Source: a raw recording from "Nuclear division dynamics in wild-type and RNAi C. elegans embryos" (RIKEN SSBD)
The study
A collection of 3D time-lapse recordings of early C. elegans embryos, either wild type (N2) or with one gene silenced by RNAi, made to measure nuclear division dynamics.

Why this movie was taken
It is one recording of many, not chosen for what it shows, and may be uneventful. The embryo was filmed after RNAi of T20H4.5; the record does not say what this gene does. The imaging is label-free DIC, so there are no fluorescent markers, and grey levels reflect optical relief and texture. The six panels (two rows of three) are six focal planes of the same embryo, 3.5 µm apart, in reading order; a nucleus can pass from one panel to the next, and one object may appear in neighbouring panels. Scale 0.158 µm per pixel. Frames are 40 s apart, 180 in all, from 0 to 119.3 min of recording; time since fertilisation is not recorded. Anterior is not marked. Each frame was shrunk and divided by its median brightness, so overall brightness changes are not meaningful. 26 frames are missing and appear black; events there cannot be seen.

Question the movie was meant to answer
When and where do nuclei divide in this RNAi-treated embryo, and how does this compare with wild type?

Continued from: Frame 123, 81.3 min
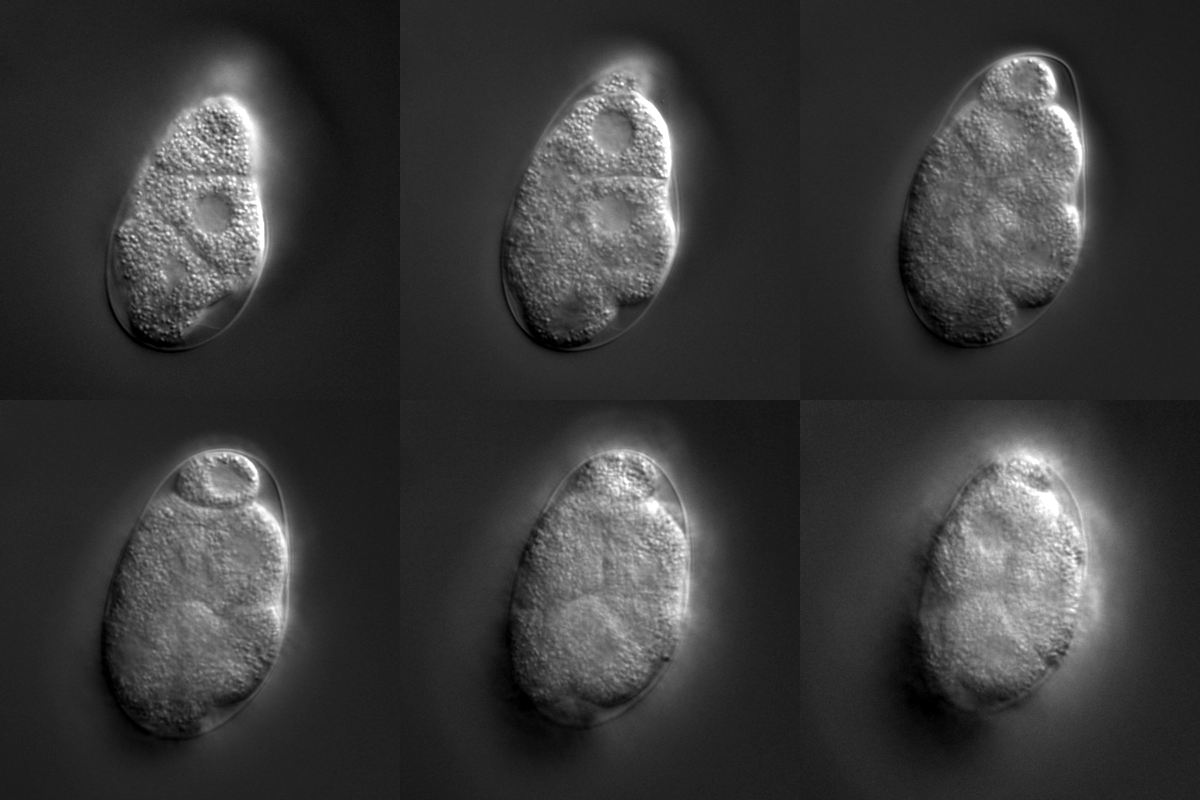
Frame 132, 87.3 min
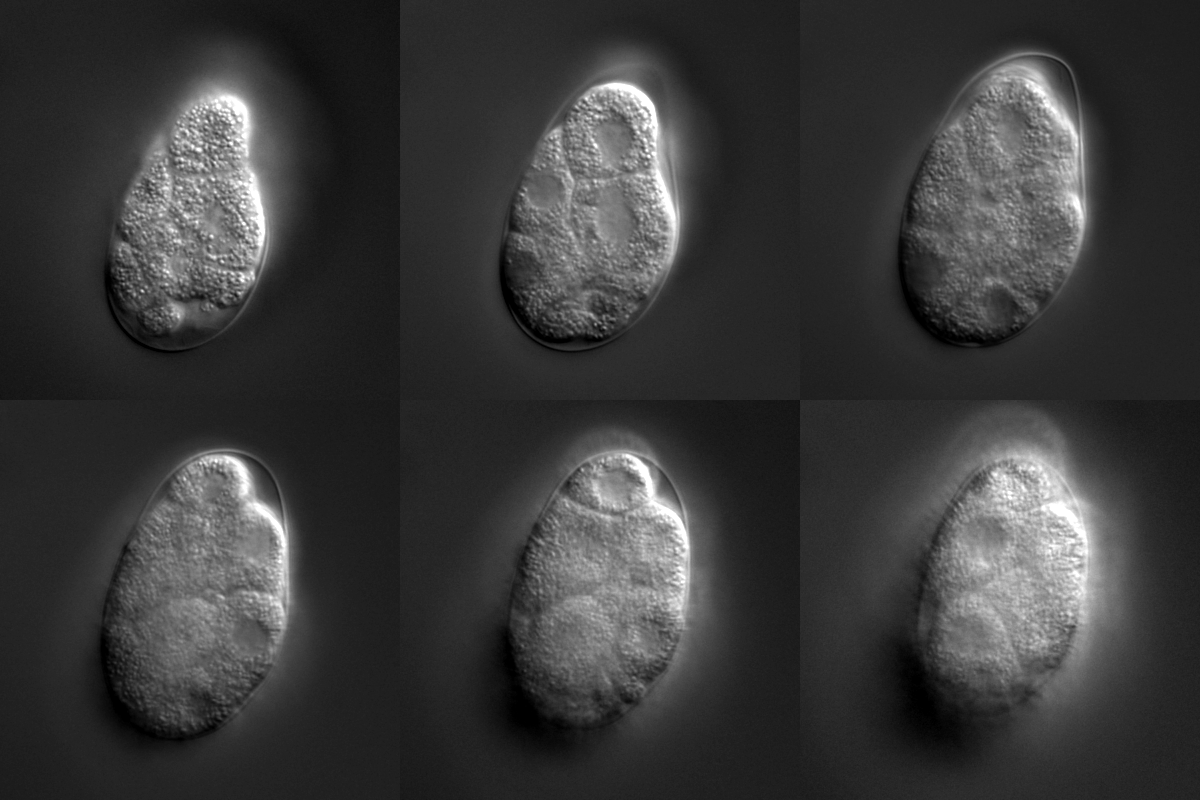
The AB granddaughters are dividing as a near-synchronous group, taking the embryo toward 12 cells, and MS is probably following them into mitosis. New indentations cut the flank beside MS and E by 82.6–83.3 min, and by 85.3 min fresh boundaries cross the flank, anterior end and deeper planes. This supports reading the earlier anterior cleft as part of mitosis, though not all four furrows can be followed. A small daughter beside E and MS, and another in the fourth plane, show clear nuclei by 85.3–87.3 min, consistent with nuclear reassembly.

MS's nucleus is crisp at 85.3 min, less even at 86.6 min and stretched without a clear rim by 87.3 min, so envelope breakdown is probably under way about 7 min after the AB cells. E keeps its nucleus, as does a deep posterior cell, probably C.

P3 sinks from the fourth to the fifth plane while E extends over it toward the posterior tip, probably because dividing neighbours and changing contacts displace them. AB-before-MS order still looks wild type.

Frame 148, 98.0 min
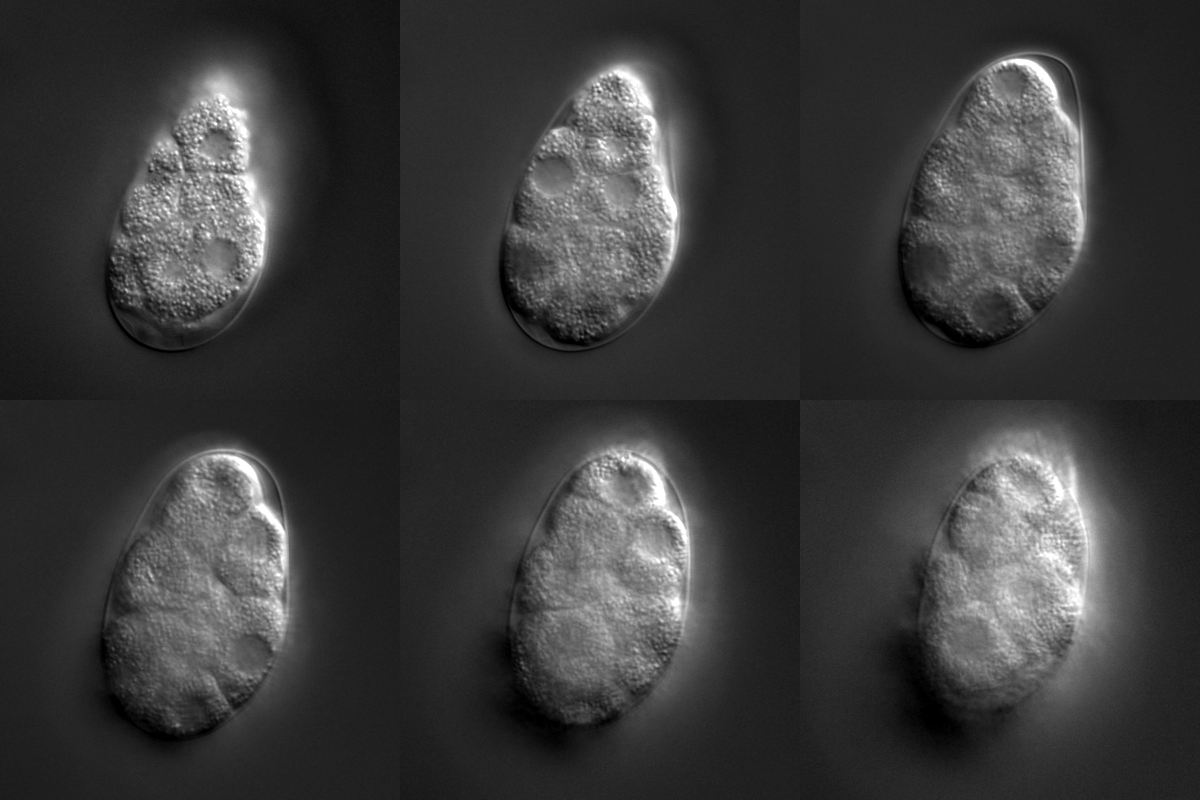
MS and E divide in quick succession, taking the embryo to about 14 cells, and C probably follows into mitosis. By 90.6 min a deep cleft splits MS, while E has lost its crisp nucleus and elongates toward the posterior tip. E therefore broke down its envelope within about 3 min of MS. By 92.6–98.0 min nuclei are growing in both MS daughters, one in the first plane and one in the second, and in the presumptive E daughters, the shallower in the first plane and the more posterior in the third. This suggests that E divided lengthwise with a tilt in depth.

C's large nucleus is clear in the deep planes at 92.6 min but has faded by 96.0 min, so its envelope probably broke down between, unless C moved in depth. P3 keeps its nucleus, now last in line, and the traceable AB nuclei remain discs, still in interphase or early prophase. The order AB, MS, E, C matches wild type; about 26 min from EMS's breakdown to MS's is perhaps slow, with temperature unknown.

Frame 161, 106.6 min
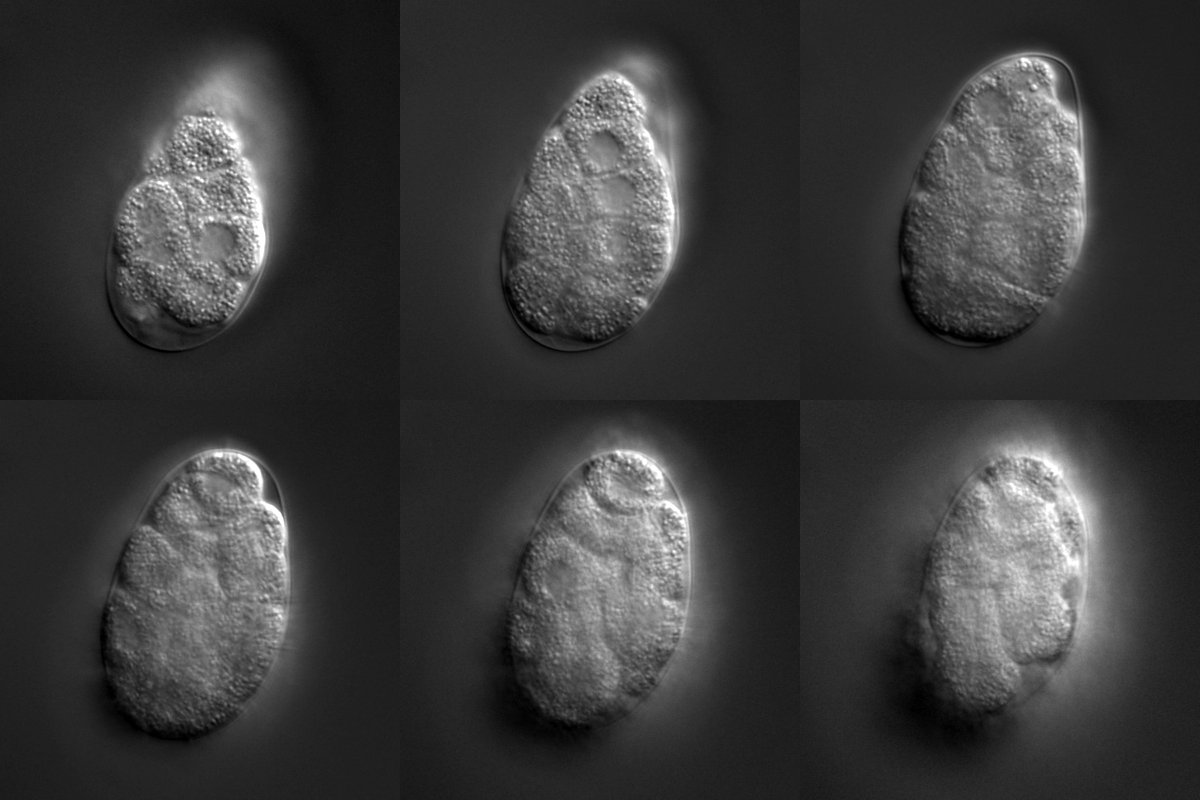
C finishes its division early in the interval, and the eight AB cells then enter mitosis as a group ahead of the MS and E daughters, the wild-type order. C's large clear zone is replaced by two nuclei in neighbouring deep planes by about 101 min, probably its daughters', giving about 15 cells.

Anterior AB nuclei are still crisp in the third plane at 101.3 min and rimless by 103.3–104.0 min, when another AB cell already has an elongated clear zone, probably its spindle. A flank AB cell loses its nucleus by 105.3 min, and a deep anterior one by 106.6 min, so breakdown spreads over several minutes. By 106.6 min new boundaries cross the third and deeper planes, so some cells are probably in cytokinesis. About 23–26 min since the last AB breakdown shows no marked further slowing, but a wild-type embryo of this collection takes only about 17 min between the matching furrows.

Both MS daughters keep crisp nuclei. The shallower E daughter's nucleus sinks from the first to the second plane by 104.0 min. This might anticipate gastrulation, in which E cells ingress at about 26 cells [PMC7972452], but crowding by rounding neighbours could also push it down.

P3 has probably entered mitosis: its nucleus is round until about 104 min and becomes a broad clear zone by 105.3 min, with no furrow yet.

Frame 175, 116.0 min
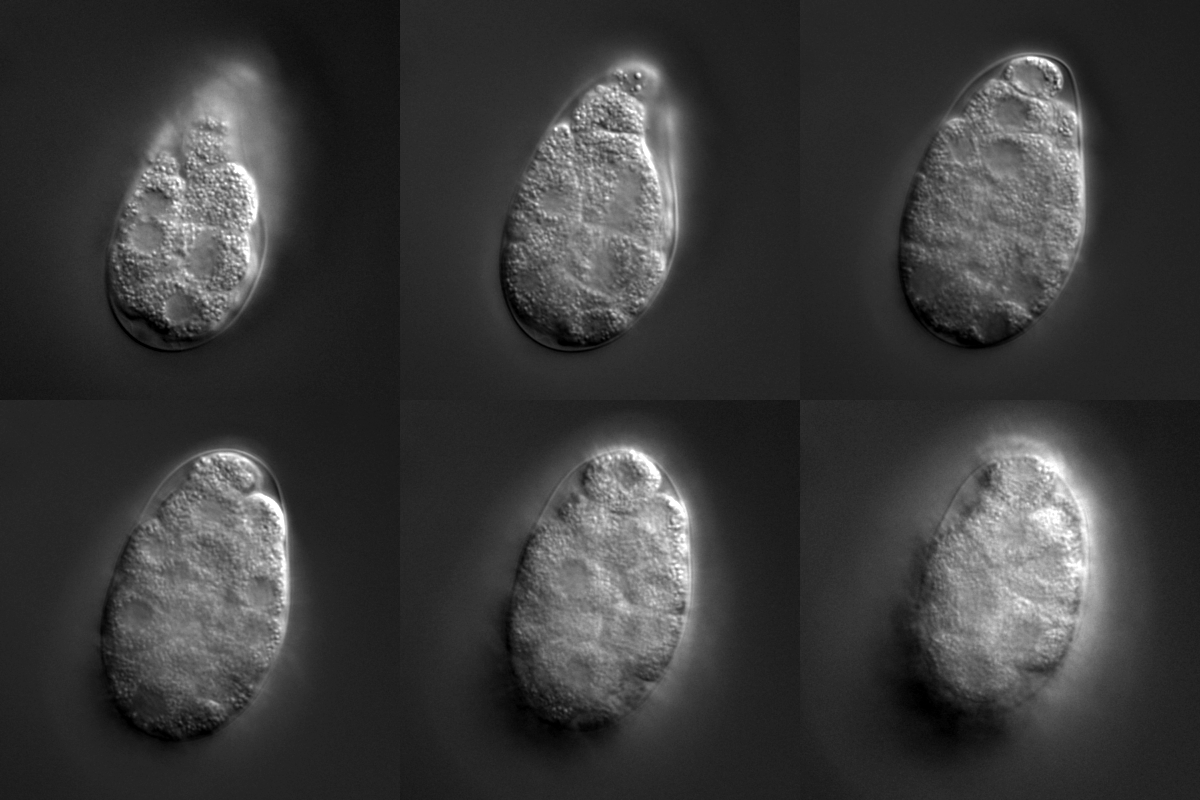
The AB cells finish their division and rebuild nuclei, completing the probable step toward 16 AB cells. The broad flank clear area becomes two compact discs by 110.0 min, and another disc appears anteriorly, so mitotic exit is fast.

P3 has probably divided too. Its broad clear area gives way to a small rounded cell set apart at the posterior tip from about 110.0 min, with its nucleus in the third plane, and a second nucleus in the fifth and sixth. These could be P4 and D, though a C daughter could occupy the deeper position.

The MS daughters follow AB into mitosis one after the other. The more posterior one has a round nucleus at 110.0 min that becomes a large, rimless clear area by 111.3 min; its sister keeps a rim until about 113 min and loses it by 115.3 min. The sharp boundary between them was already there before breakdown, so it is their contact rather than a new furrow.

Two nuclei now lie close together in the third plane beneath a posterior cell. If they are E's daughters, the shallower one has sunk again, and they stay in interphase while their MS cousins divide, as in wild type, where the E daughters' cycle is nearly twice as long [PMC7972452]. With about 24 cells, the embryo is near the stage when E ingression normally begins. This strengthens the gastrulation reading, though apical constriction itself is not resolved and dividing neighbours could still push them.

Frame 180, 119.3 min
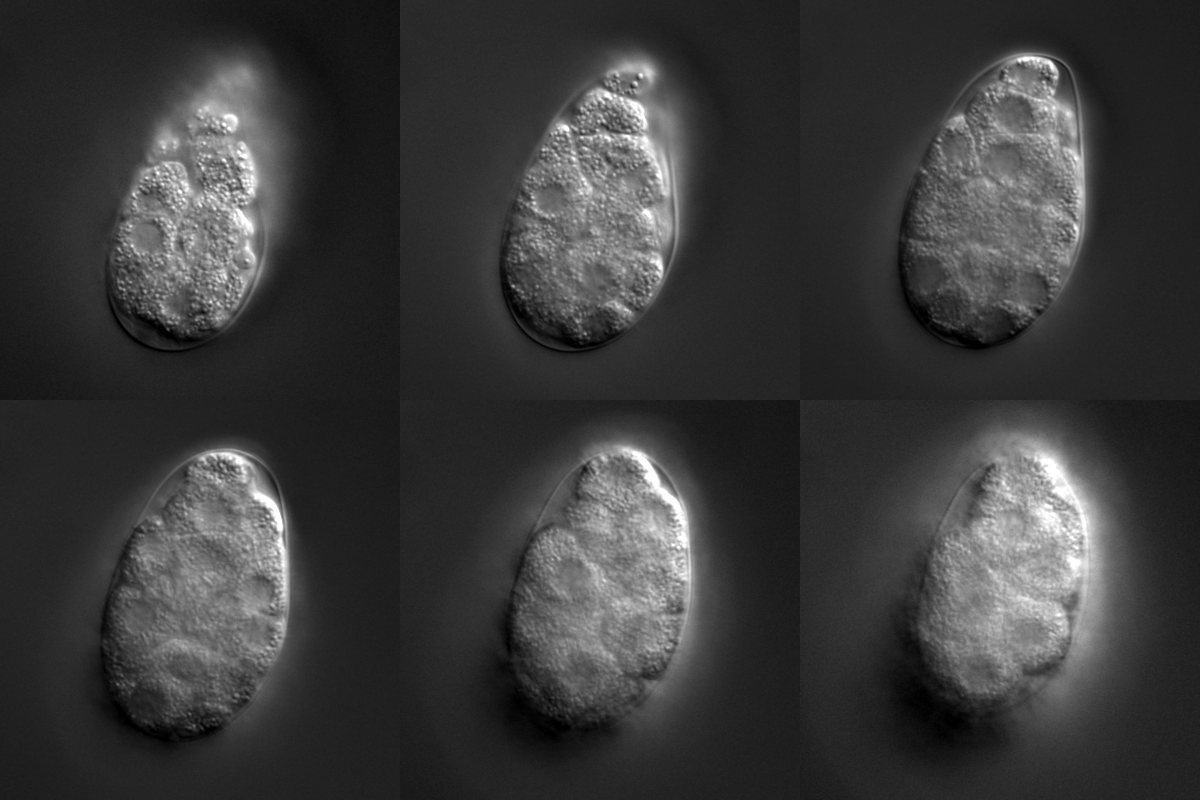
The AB daughters are in interphase, enlarging their nuclei, while the embryo keeps reshaping. Anterior nuclei become larger, clearer discs in the third to sixth planes, and a rounded flank cell with a distinct nucleus emerges in the fifth. These fit continued nuclear import, helped by small depth shifts: one flank nucleus fades from the first plane as it sharpens in the second.

Boundaries across the MS region deepen into clefts from about 117.3 min, supporting MS-daughter division, although completion is not resolved. Small protrusions appear on that flank at 118.6–119.3 min. They may be pressure-driven blebs where cortex detaches during contraction, but could be the edges of neighbouring cells.

Both presumptive E daughters keep crisp nuclei, and the more anterior now also shows in the fourth plane. This modestly favours ingression, though nuclear growth alone could extend it there.

The posterior nucleus in the fifth plane fades, through movement or perhaps approaching mitosis. Recording ends with lineage order wild-type-like but cycles clearly longer than in the wild-type embryos of this collection; assigning that to the RNAi still needs temperature-matched controls.

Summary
The zygote uses cortical polarity, microtubule pulling and actomyosin rings to make unequal daughters that then cycle at different rates. The pronuclei meet by 4.7 min as the pseudocleavage furrow relaxes, then centre and rotate by 8.0 min. Their envelopes break down at about 11–12 min, the cortex indents at 15.3 min, and by 18.7 min a membrane separates large anterior AB from smaller posterior P1. AB's envelope is lost around 33 min; AB begins cleaving by 36.7 min and P1 at 40.7 min. The AB daughters follow from about 58.7 min, EMS by 64.6 min and P2 from 70.0 min.

The next round keeps this order: AB cells lose envelopes at about 78–80 min, MS about 87 min, E about 88 min, then C by 96 min. The AB cells enter mitosis again from about 102 min and finish by 110 min, P3 probably divides by 110 min, and the MS daughters enter mitosis from about 111 min. Between divisions, cells rebuild and enlarge their nuclei, flatten their contacts and rearrange inside the rigid shell. The presumptive E daughters sink late. Molecular activities are inferred, since DIC shows only nuclei, granules and cell boundaries.

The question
The movie answers the question partly. Order, unequal P-lineage divisions and the lengthwise axes of P1 and EMS look wild type. Later, not every AB, C or P3 division can be followed across 3.5 µm planes, and missing frames widen some timings.

Timing is clearly slower than wild type. Successive AB-lineage furrows are about 21, 22, 23 and 25 min apart. Two wild-type embryos of the same collection take 14–15 min for the first of these intervals, and one followed further takes about 14, 15 and 17 min for the next three. A second T20H4.5 RNAi embryo takes about 24–26 min for its first two. T20H4.5 encodes a mitochondrial complex I subunit [PMC4463008], so energy shortage is a plausible cause. Temperature and knockdown strength are unrecorded and few embryos were compared, so the link to the gene remains probable rather than proven.

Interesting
1. P1's furrow trails AB's by 4–5 min, against about 1–3 min in two wild-type embryos. P1 may be delayed more than AB, for example if limited energy or slow DNA replication engages a checkpoint more strongly in P1. Confidence is moderate for the lag and low for the cause. Timing many embryos at fixed temperature, with and without checkpoint knockdown, would test it.

2. The presumptive E daughters sink during 98–119.3 min, and their nuclei persist in deeper planes while their MS cousins divide. This could be early gastrulation by apical constriction, which normally starts near 26 cells [PMC7972452], or passive displacement by dividing neighbours. Confidence is low to moderate, because lineage identity is inferred. An endoderm reporter with apical myosin would distinguish these, as would blocking neighbour divisions.

3. Small rounded protrusions line the shallow flank at 118.6–119.3 min, beside the dividing MS daughters. They could be blebs from high cortical tension or weak membrane attachment, or just edges of neighbouring cells. Confidence is low. Fast membrane and actin imaging would show whether they inflate and retract, and comparing controls would show whether RNAi matters.

